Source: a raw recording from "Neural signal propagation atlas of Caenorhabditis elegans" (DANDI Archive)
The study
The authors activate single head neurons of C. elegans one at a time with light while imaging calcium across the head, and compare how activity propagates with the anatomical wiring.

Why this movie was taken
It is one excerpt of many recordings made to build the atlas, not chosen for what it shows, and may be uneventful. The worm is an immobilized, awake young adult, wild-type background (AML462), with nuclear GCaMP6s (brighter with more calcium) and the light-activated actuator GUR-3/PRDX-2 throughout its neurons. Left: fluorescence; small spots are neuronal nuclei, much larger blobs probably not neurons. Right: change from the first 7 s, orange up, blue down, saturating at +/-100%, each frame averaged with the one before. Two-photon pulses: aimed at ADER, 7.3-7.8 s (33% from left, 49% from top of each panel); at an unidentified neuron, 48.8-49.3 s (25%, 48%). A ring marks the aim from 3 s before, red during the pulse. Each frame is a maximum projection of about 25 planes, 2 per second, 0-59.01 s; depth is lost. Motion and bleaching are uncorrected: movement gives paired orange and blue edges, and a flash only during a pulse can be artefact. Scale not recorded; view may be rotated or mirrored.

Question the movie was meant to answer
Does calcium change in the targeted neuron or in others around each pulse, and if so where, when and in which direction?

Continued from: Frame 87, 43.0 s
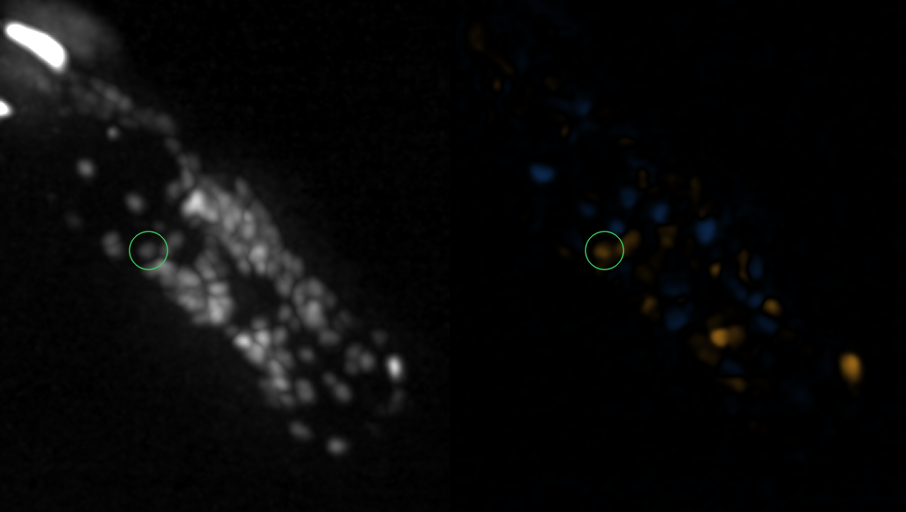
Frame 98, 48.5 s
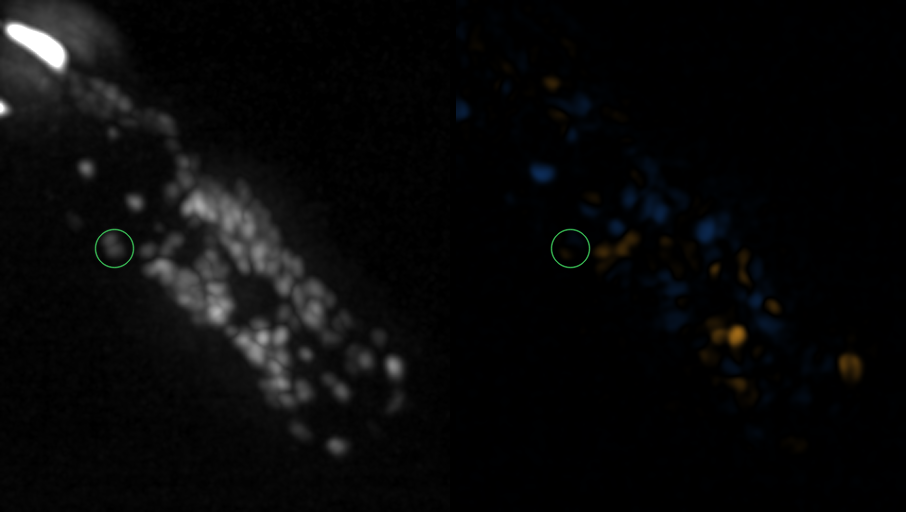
The next target, an unidentified outer neighbour of ADER, is still at rest. Its ring marks only the aim, and the nuclei inside stay close to baseline from 46.0 to 48.5 s, giving a useful reference for the coming pulse. ADER and its partner are not fully reset: their residual rise holds until about 46.5 s and then weakens, so later changes there must be judged against it.

Front activity passes between neighbours. The formerly strong neuron keeps a moderate rise and then fades, while the neuron beside it climbs to match it by 46-46.5 s. Both dip at 47.0-47.5 s, probably a change of sampled depth since the ganglion does not shift sideways, then only the neighbour rebounds, to about twice its resting brightness. Its slow growth since the late 30s supports calcium entry, probably spontaneous.

The nose-end nucleus loses much of its increase by 48.5 s, but its changing outline suggests depth contributes. The brightest sparse nucleus remains evenly below baseline, now near 55-60% of its starting level, as do a few nuclei in the opposite ganglion. The typical nucleus has hardly dimmed, so bleaching does not explain these falls and lower calcium probably does.

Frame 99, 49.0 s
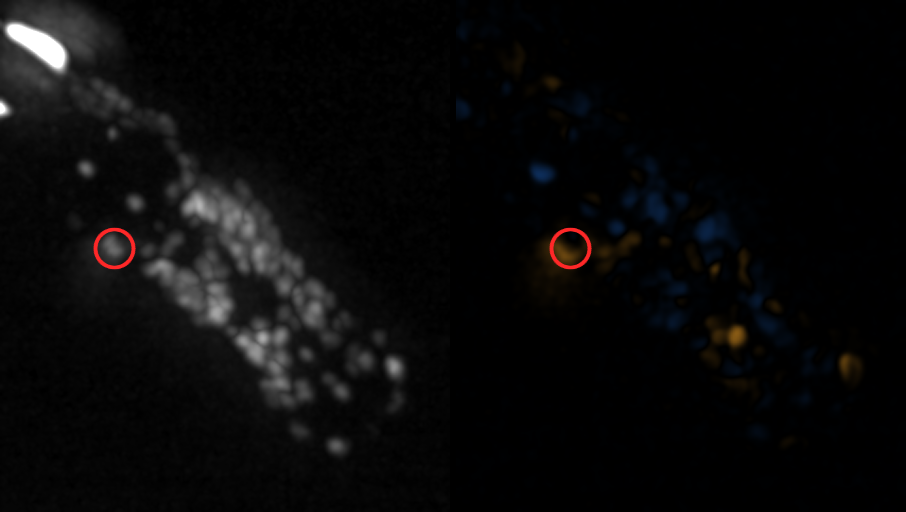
The unidentified neuron is now being stimulated, but its nucleus gives no trustworthy calcium response yet. The brightening is strongest in one part of the ring, yet it also spreads as a diffuse haze past the nucleus into tissue with few visible neurons, and raw fluorescence shows the same faint glow. Calcium-bound GCaMP6s should brighten a discrete nucleus, so most of this is probably stimulation light or fluorescence it excites directly. A small, real rise could be hidden beneath it. ADER's brightening during its own pulse likewise faded before its slow rise began about 3 s later, so the next several seconds are the real test.

No other neuron has visibly responded. ADER and its partner keep their weak residue, so light reaching them has had no clear effect so far. The active front neuron stays strongly raised, and the brightest sparse nucleus remains below baseline; both states began before this pulse.

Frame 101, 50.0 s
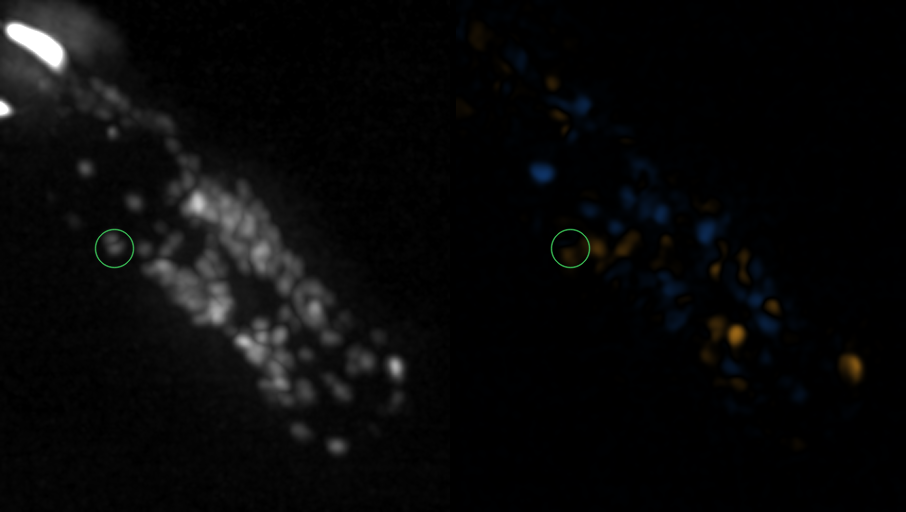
The unidentified neuron shows no calcium response so far, and the collapse of its brightening now that the light is off supports the artefact reading. In raw fluorescence the glow in the ring and the haze are strongest at 49.0 s and largely gone by 49.5 s; only a faint patch remains by 50.0 s. GCaMP6s would not normally clear a strong calcium rise that quickly, whereas light-excited fluorescence stops with the pulse, and averaging makes it seem to last until 49.5 s. Both nuclei inside the ring flashed, so both received light. A weak rise in one of them cannot be excluded, nor can a slow one like ADER's, which took about 3 s.

No propagation is evident. ADER looks marginally brighter at 50.0 s, but no more than its usual flicker, and its partner is unchanged. The active front neuron stays strongly raised. The nose-end nucleus regains an even increase and is brighter in raw fluorescence, which may be renewed spontaneous calcium entry, though its flicker with depth makes refocusing possible.

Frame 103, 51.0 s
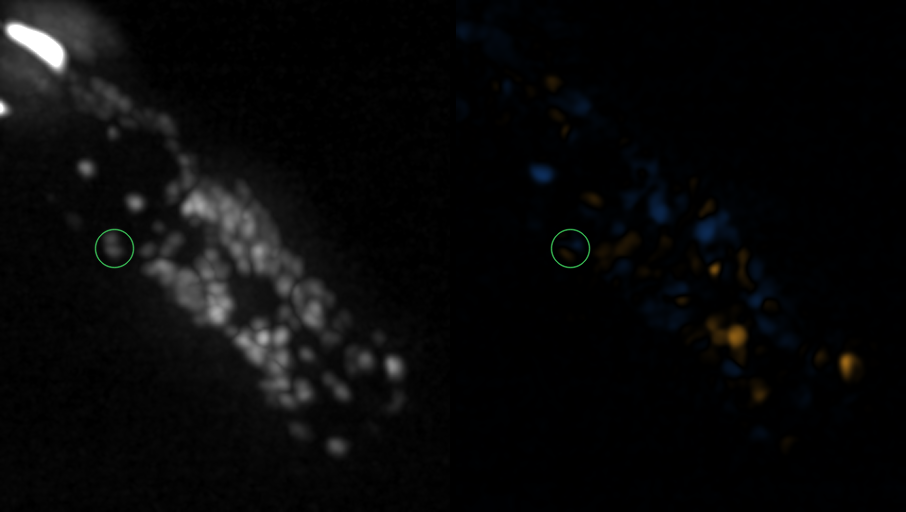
The second target still shows no calcium response about 1.7 s after its pulse. The last faint patch in its ring is gone by 50.5 s, and the small paired rise and fall there at 51.0 s looks like displacement. This strengthens the artefact reading, although a slow rise like ADER's, at about 3 s, is not yet excluded. ADER's weak residual rise fades further, with its partner easing slightly, so the new pulse has not re-excited them.

A nucleus toward the presumed nose from the active front neuron leaves its baseline abruptly at 50.5 s and stays up, nearly half brighter, at 51.0 s. Its rise is fairly even and the front of the head is not shifting sideways, which would suit calcium entry. Small depth changes still make nuclei flicker, so it needs confirming before being linked to the pulse. It did not flash with the light, so direct stimulation is unlikely. The front neuron and nose-end nucleus stay raised, continuing activity that predates the stimulation.

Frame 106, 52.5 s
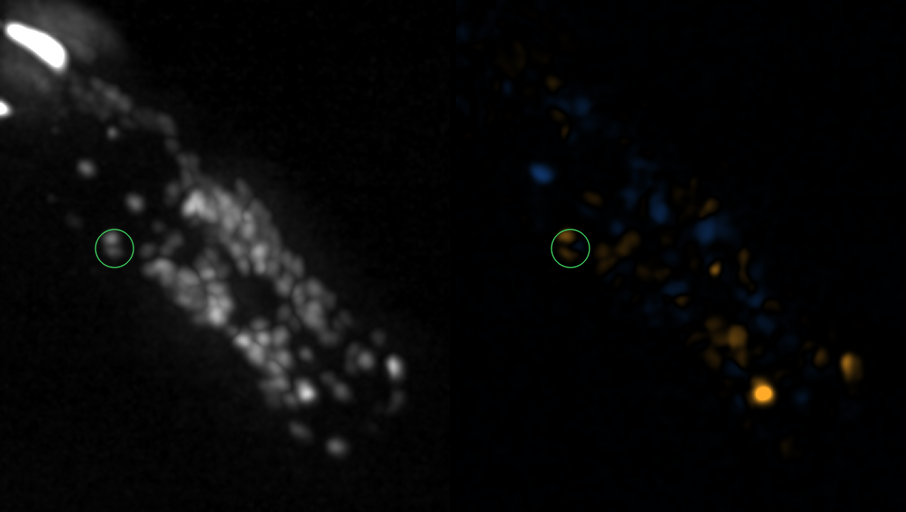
The second target may now be starting a slow calcium response. Both nuclei inside its ring brighten on one side from 51.5-52.0 s, and the one farther from ADER strengthens again by 52.5 s, with raw fluorescence also higher. A start 2-3 s after the pulse resembles ADER's delay and would suit a gradual build-up of GUR-3/PRDX-2 signalling. A slight fall beside these increases means displacement still contributes, so continued growth is needed. ADER and its partner keep only a weak residue, with no clear re-excitation.

The nose-side nucleus I wanted confirmed at 51.0 s is truly active: its even rise nearly saturates by 52.5 s, and it becomes one of the brightest nuclei in raw fluorescence. Strong calcium entry, probably through voltage-gated channels, fits this acceleration better than movement. But its rise began before the target's became visible, so spontaneous activity is at least as likely as propagation. The previously active front neuron fades meanwhile, suggesting that its calcium is being cleared.

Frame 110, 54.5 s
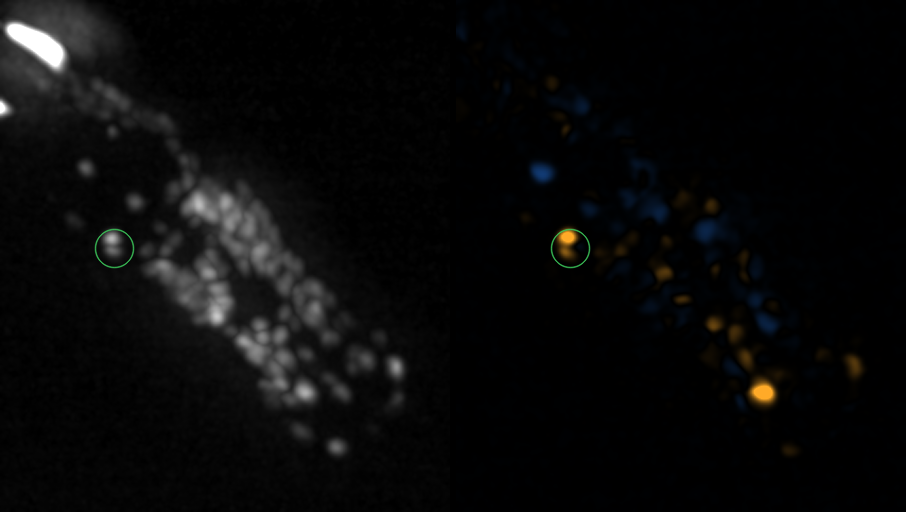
The second target's slow calcium response now looks real. Within its ring, the nucleus that was strengthening at 52.5 s climbs steadily to about three times its resting brightness by 54.5 s. The adjoining nucleus rises more modestly. The slight fall beside them hardly changes while the increases grow, so displacement alone no longer explains them. As in ADER, a gradual rise seconds after the light suggests slow GUR-3/PRDX-2 signalling that eventually drives calcium entry. Which nucleus was the intended target is unclear; both flashed during the pulse, so both may be stimulated directly, though coupling or blurred signal could also raise the weaker one.

ADER and its partner lose most of their residual rise, so nearby stimulation has not re-excited them. One nucleus in ADER's ganglion brightens by about half at 54.0-54.5 s, beginning near 52.5 s. It is one of the two beside ADER that rose after the first pulse, and its counterpart in the opposite ganglion rises with it, as before. They may be followers, but they also rose weakly together near 36 s without any light, so their own shared activity is as likely. The strongly active nose-side neuron stays near its peak, while the formerly active front neuron keeps fading, continuing activity that began before this response was clear.

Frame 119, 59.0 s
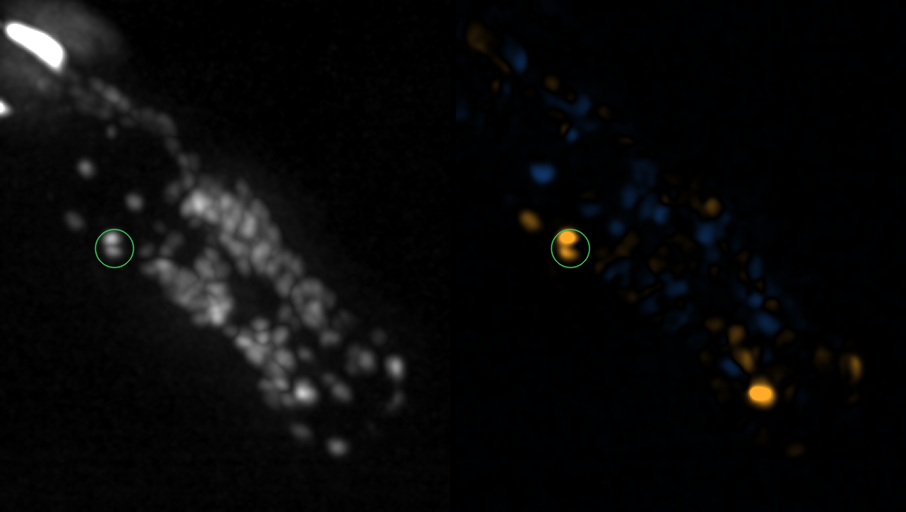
The second target is holding its calcium response, and a dim sparse nucleus behind the ganglia now joins it, the same one that rose after ADER was stimulated. The stronger nucleus in the ring stays about three times its resting brightness almost 10 s after the light, and its neighbour strengthens by 57.0-57.5 s, as continuing GUR-3/PRDX-2 drive and slow calcium clearance could produce.

The recruit leaves baseline at about 54-54.5 s, is clear by 57.0 s and is still rising at 59.0 s, then about two and a half times its resting brightness. Its first visible rise comes about 5 s after the pulse, close to the 5-6 s after ADER's. That repeat makes spontaneous coincidence less likely than I first thought, and would fit slow multistep or extrasynaptic signalling, though two pulses cannot prove it. It flashed during neither pulse, which argues against stray stimulation.

The nucleus beside ADER that rose at 54.0-54.5 s, and its counterpart in the opposite ganglion, fade by 56-57 s, so neither is a confirmed follower. ADER and its partner show no re-excitation, while the nose-side neuron stays strongly active, probably independently.

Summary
C. elegans head neurons signal through graded potentials, synapses, gap junctions and released transmitters; nuclear GCaMP6s reports each cell's calcium. Light on GUR-3/PRDX-2 should depolarize the target. ADER flashed during its pulse (7.3-7.8 s), fell back at once, then rose from about 10 s to four times rest by 13.0 s. A partner toward the opposite ganglion rose almost together with it, and a sparse nucleus behind the ganglia followed from 13-14 s. Two nuclei beside ADER and one in the opposite ganglion rose weakly from about 16 s. ADER and its partner faded to about a fifth of their peaks by 43 s.

Several front neurons activated in turn on their own schedules: two from 23-24.5 s, one holding a plateau until about 39.5 s, a neighbour from about 37 s, and another from 50.5 s. These are probably spontaneous.

The second pulse (48.8-49.3 s) produced a diffuse artefact, then a slow rise in two adjoining nuclei from about 51.5-52 s, still high at 59.0 s. The same sparse nucleus rose again from about 54 s. Brief jumps of the tissue behind the ganglia, probably muscular, recurred until 34 s and then stopped; the ganglia barely moved.

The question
Yes for the aimed sites, only possibly for others. Calcium rises at both aimed sites, about 3 s after each pulse and lasting well beyond it: ADER by 13.0 s, still raised at 33.0 s, and two nuclei in the second ring by 54.5-59.0 s. Both of those flashed in the pulse, so either or both could be directly stimulated. The flashes at 7.5 and 49.0 s are mostly artefact. Several targets in other animals show the same sequence, a one-sweep flash and then a slow, sustained rise, so these are probably true light responses.

ADER's partner (13.0 s) and the sparse nucleus (18.0 s, 59.0 s) also rise and did not flash, making them the best candidates for propagation. The front-neuron activity at 25.5, 33.0 and 59.0 s has no demonstrated link to the pulses. The brightest sparse nucleus rose by about a third at 12-20 s, then fell from 39 s to half its starting level, and one nucleus of the opposite ganglion sank by about 40% between 15 and 35 s. The typical nucleus lost only about 5%, so bleaching does not explain these decreases, but neither is tied to a pulse. One trial per target cannot separate propagation from spontaneous activity.

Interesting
1. The dim sparse nucleus began rising about 5-6 s after both pulses, although the two targets did not visibly excite each other and the light did not make it flash. It may receive convergent, perhaps extrasynaptic, input. Confidence is low to moderate. Repeated and sham pulses would test it, followed by unc-31 mutants, which impair dense-core vesicle release, and dopamine-deficient cat-2 mutants.

2. Both aimed sites responded only after about 3 s, and targets in other animals lagged by about 2-4 s. GUR-3/PRDX-2 signalling may build slowly, or calcium may reach the nucleus late. The delay is fairly sure, its cause is not. Comparing cytoplasmic with nuclear GCaMP, and GUR-3 with a fast channelrhodopsin, would separate these.

3. One front neuron held a plateau for about 15 s, and its neighbour began rising slightly before that plateau ended, reaching its own peak near 49 s. This could be voltage-gated calcium plateaus with alternating or shared input; RMD neurons show bistable depolarization (PMC6401061). The plateau is fairly sure, the handover is not. Longer unstimulated recordings with identified neurons, then egl-19 (L-type calcium channel) mutants, would test it.

